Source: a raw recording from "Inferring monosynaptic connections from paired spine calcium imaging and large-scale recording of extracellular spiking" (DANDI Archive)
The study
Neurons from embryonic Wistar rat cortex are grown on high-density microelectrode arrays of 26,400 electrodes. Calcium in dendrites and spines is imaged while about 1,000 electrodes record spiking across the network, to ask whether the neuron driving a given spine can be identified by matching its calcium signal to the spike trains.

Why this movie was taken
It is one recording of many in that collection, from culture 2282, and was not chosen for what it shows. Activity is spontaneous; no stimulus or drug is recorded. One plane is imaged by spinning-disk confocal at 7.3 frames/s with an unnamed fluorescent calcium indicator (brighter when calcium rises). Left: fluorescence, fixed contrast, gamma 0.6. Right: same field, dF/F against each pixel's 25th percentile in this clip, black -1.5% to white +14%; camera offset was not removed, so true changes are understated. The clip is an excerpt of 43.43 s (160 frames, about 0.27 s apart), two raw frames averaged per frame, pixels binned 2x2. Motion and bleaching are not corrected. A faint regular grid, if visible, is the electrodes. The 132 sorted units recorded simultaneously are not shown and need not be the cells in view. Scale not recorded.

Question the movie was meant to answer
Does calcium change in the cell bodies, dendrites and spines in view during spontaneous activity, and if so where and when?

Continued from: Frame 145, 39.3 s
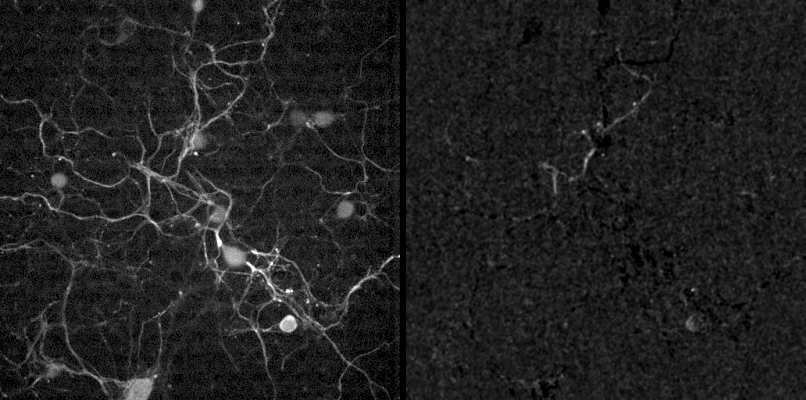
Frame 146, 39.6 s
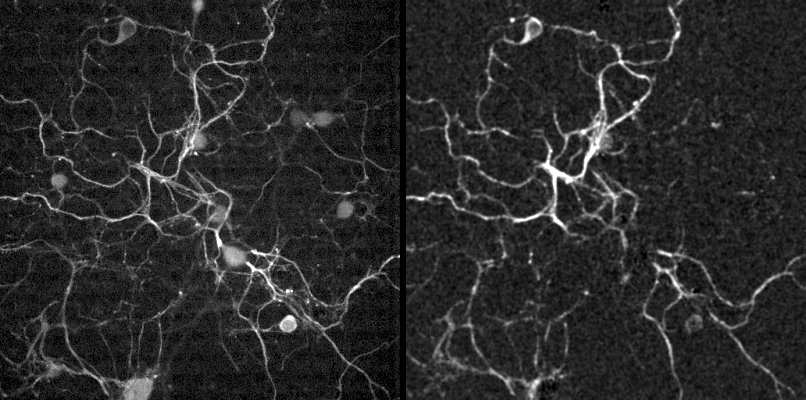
The network ignites into another full burst within one frame interval, so what looked at 39.3 s like the looping neuron firing alone was the lead-in. The upper, left, lower-left and lower-right arbors fill along their length, and the vertical dendrite with its right-hand branch goes from below reference to strongly raised, as recruitment of a separate neuron would produce. The looping arbor has now led several bursts, including those at 24.9 and 32.5 s, but not all: it was silent before 29.0 s, when the vertical dendrite moved first. That makes it a frequent early responder, and shared input could still drive both it and the burst. Privileged neurons that consistently fire first at burst onset are known from other cultured networks (PMC3704672).

Calcium enters the somata more slowly. The upper-left cell body again has a bright rim around a darker centre, and the upper central soma rises only modestly while the thick dendrite beside it is intensely filled. The right-hand somata barely respond, and the lower-right soma's faint rise is little changed.

The beads beside the soma and on the diagonal dendrite remain prominent during arbor-wide firing, so small compartments filling more is now at least as likely as isolated synaptic input.

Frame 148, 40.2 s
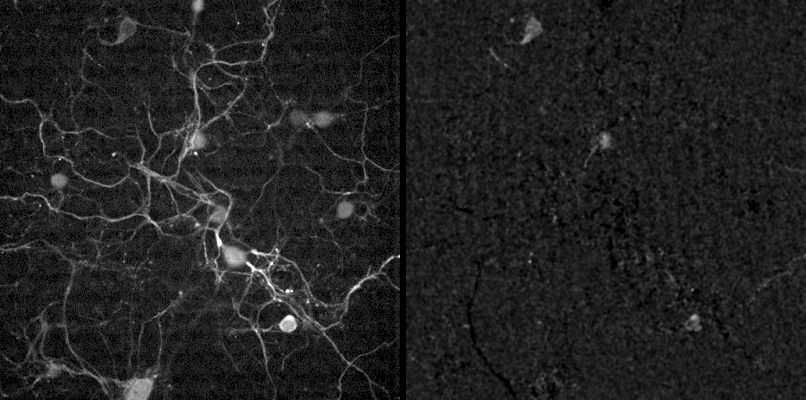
The neurons have stopped firing and clear the burst in about 0.6 s. By 39.9 s the lower-left dendrites are almost empty, while upper, central, left and lower-right arbors are dimmer but still raised. By 40.2 s nearly all are dark, so pumps and buffers have outpaced any remaining entry everywhere.

The somata again lag. The upper-left cell body fills across its centre at 39.9 s, its rim by then no brighter than before, and the upper central soma brightens while its dendrites fade. Both remain raised at 40.2 s, as slow inward diffusion and clearance would produce. The central soma's residue runs into the thick curved dendrite below, its likeliest stem. The diagonal dendrite probably belongs to it as well, since the two have repeatedly risen together, while the vertical one appears to be another cell's.

Beads on the diagonal dendrite fade with their shaft, favouring spike-driven filling over isolated input. A long lower-left dendrite falls below reference without a bright parallel edge, so sideways movement is less likely than fuller clearance, though a focus shift remains possible. The lower-right soma's faint rise, present before the burst, is slightly stronger at 39.9 s, so a small burst-related part cannot be excluded.

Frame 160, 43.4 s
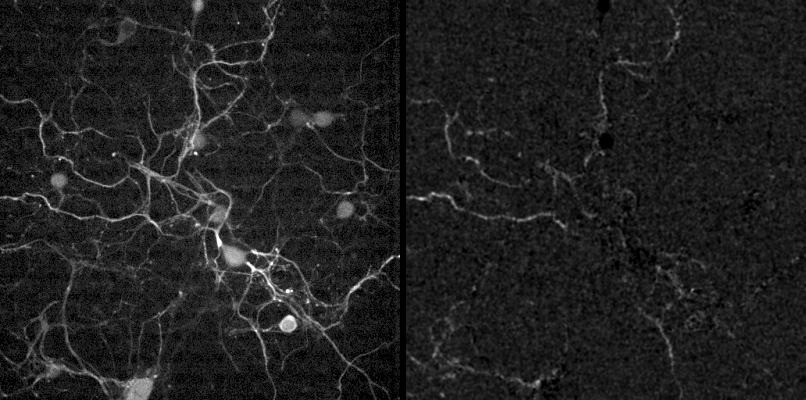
The cells in view rest for more than 2 s, then fire again as the clip ends. The rest is local rather than network-wide, since the array still records a modest peak of spiking at 41.8 s while these dendrites stay empty. Most somatic residue has gone by 40.7 s, when the looping arbor flickers faintly. The upper central soma, vertical dendrite and other central branches then sink below reference, lowest at about 42.3 s, as continued clearance without firing would produce. The lower-left dendrites do the reverse, low at 40.7 s and faintly raised from 41.2 s, so that neuron may fire sparsely during the lull.

By 43.4 s the vertical dendrite with its right-hand branch, long left dendrites and lower-right arbor rise together, a moderate event caught early or involving few spikes. The looping arbor barely joins, the upper-left soma has not responded, and the upper central soma remains a compact dark disc beside the filling vertical dendrite. That is expected if this soma belongs to the looping neuron, which has not fired strongly, though a soma still waiting for calcium cannot be excluded. This event therefore starts without the looping arbor's lead.

The lower-right soma's rise fades by 41.2 s. The left-hand spot brightens slowly to 42.3 s amid dark dendrites. It ignored the 39.6 s burst and has waxed and waned before over many seconds, so it looks like a slow local change, in calcium, focus or contents, rather than a synaptic event.

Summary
These cortical neurons excite one another recurrently, so spikes gather into bursts. Back-propagating spikes probably open calcium channels throughout each arbor, then pumps and buffers clear the calcium. Calcium is already raised at 0.0 s. Strong shared events follow at 4.9, 11.5, 13.1, 14.5, 16.1, 17.5, 18.6, 24.9, 29.0, 32.5 and 39.6 s, with weaker ones including 2.5, 4.1, 8.2, 9.6, 20.5, 22.4, 23.5, 26.8, 27.9, 31.1, 35.2, 36.1 and 43.4 s. Of the 19 large peaks in the array-wide spiking, 17 are followed within about 0.3 s by calcium in view; those at 30.4 and 41.8 s are not. From 11.5 to 18.6 s bursts come every 1.1–1.6 s, then weaken and space out, so there is no fixed rhythm. Recruitment can occur within one 0.27 s interval (39.3 to 39.6 s), and dendrites mostly empty in 0.3–0.6 s. Somata fill and empty later. Membership varies: the upper-left soma stays dark at 29.0 s and joins fully at 32.5 s. Between bursts, one looping central arbor fires with few partners (6.3, 7.6, 27.3, 34.1 s). The cells in view are quiet from about 40.7 s until a moderate event closes the clip.

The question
Yes for dendrites and some cell bodies; not convincingly for spines. Dendritic calcium clearly changes, rising along whole arbors in the upper, central, left and lower-right field at 0.0, 14.5 and 24.9 s and falling to traces at 32.8 s. The upper-left and upper central cell bodies change too, outlasting their dendrites at 32.8 s. In strong bursts they rise by roughly 80% and 30% once the camera offset is allowed for, while the right-hand somata manage only a few percent. Beads on the diagonal dendrite rise and fade with their shaft (39.1–40.2 s), which favours spike-driven filling. One left-hand spot waxes and wanes over many seconds and ignores the bursts, so it is not leftover burst calcium; slow local calcium, focus or organelles could explain it. Without the individual spike trains, no input can be assigned.

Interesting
First, at least two neurons are intertwined at the centre. The looping, curved and forked dendrites rise together with the upper central soma (6.3, 17.2, 34.1 s), while the vertical dendrite and its right-hand branch can fire without them (36.1 s; also starting at 28.7 and 43.4 s). I am fairly sure of this split; filling single cells with dye would confirm it. The looping neuron is active just before the bursts at 11.5, 14.5, 17.5, 24.9, 32.5 and 39.6 s, but not before those at 4.9, 18.6, 29.0 or 31.1 s. It is thus a frequent, not constant, early responder. Neurons that fire first at burst onset are known from other cultured networks (PMC3704672), but causation is untested here; stimulating or silencing this cell while recording spikes would test it.

Second, the upper-left soma brightens at its rim, then its centre (24.9–25.1, 39.6–39.9 s), and the rim empties first (32.5–32.8 s). Calcium may enter at the membrane and reach the nucleus late, perhaps carrying burst history to gene regulation. A delayed nuclear rise is reported in cultured hippocampal neurons (PMC9795003), although the nuclear envelope itself added no measurable delay in another study (PMC1950097), so diffusion across the cytoplasm may matter more. The sequence is fairly certain, its nuclear meaning less so. Faster imaging with a nuclear marker would test it.

Third, the bright right-hand somata barely join, and the lower-right one rises faintly out of step (from 21.3 s, at 30.9 s and before 39.6 s). They could be glia, unhealthy neurons, weakly connected cells or cells with saturated indicator. I am unsure which. Staining for cell type and viability, plus patch recording, would separate these.

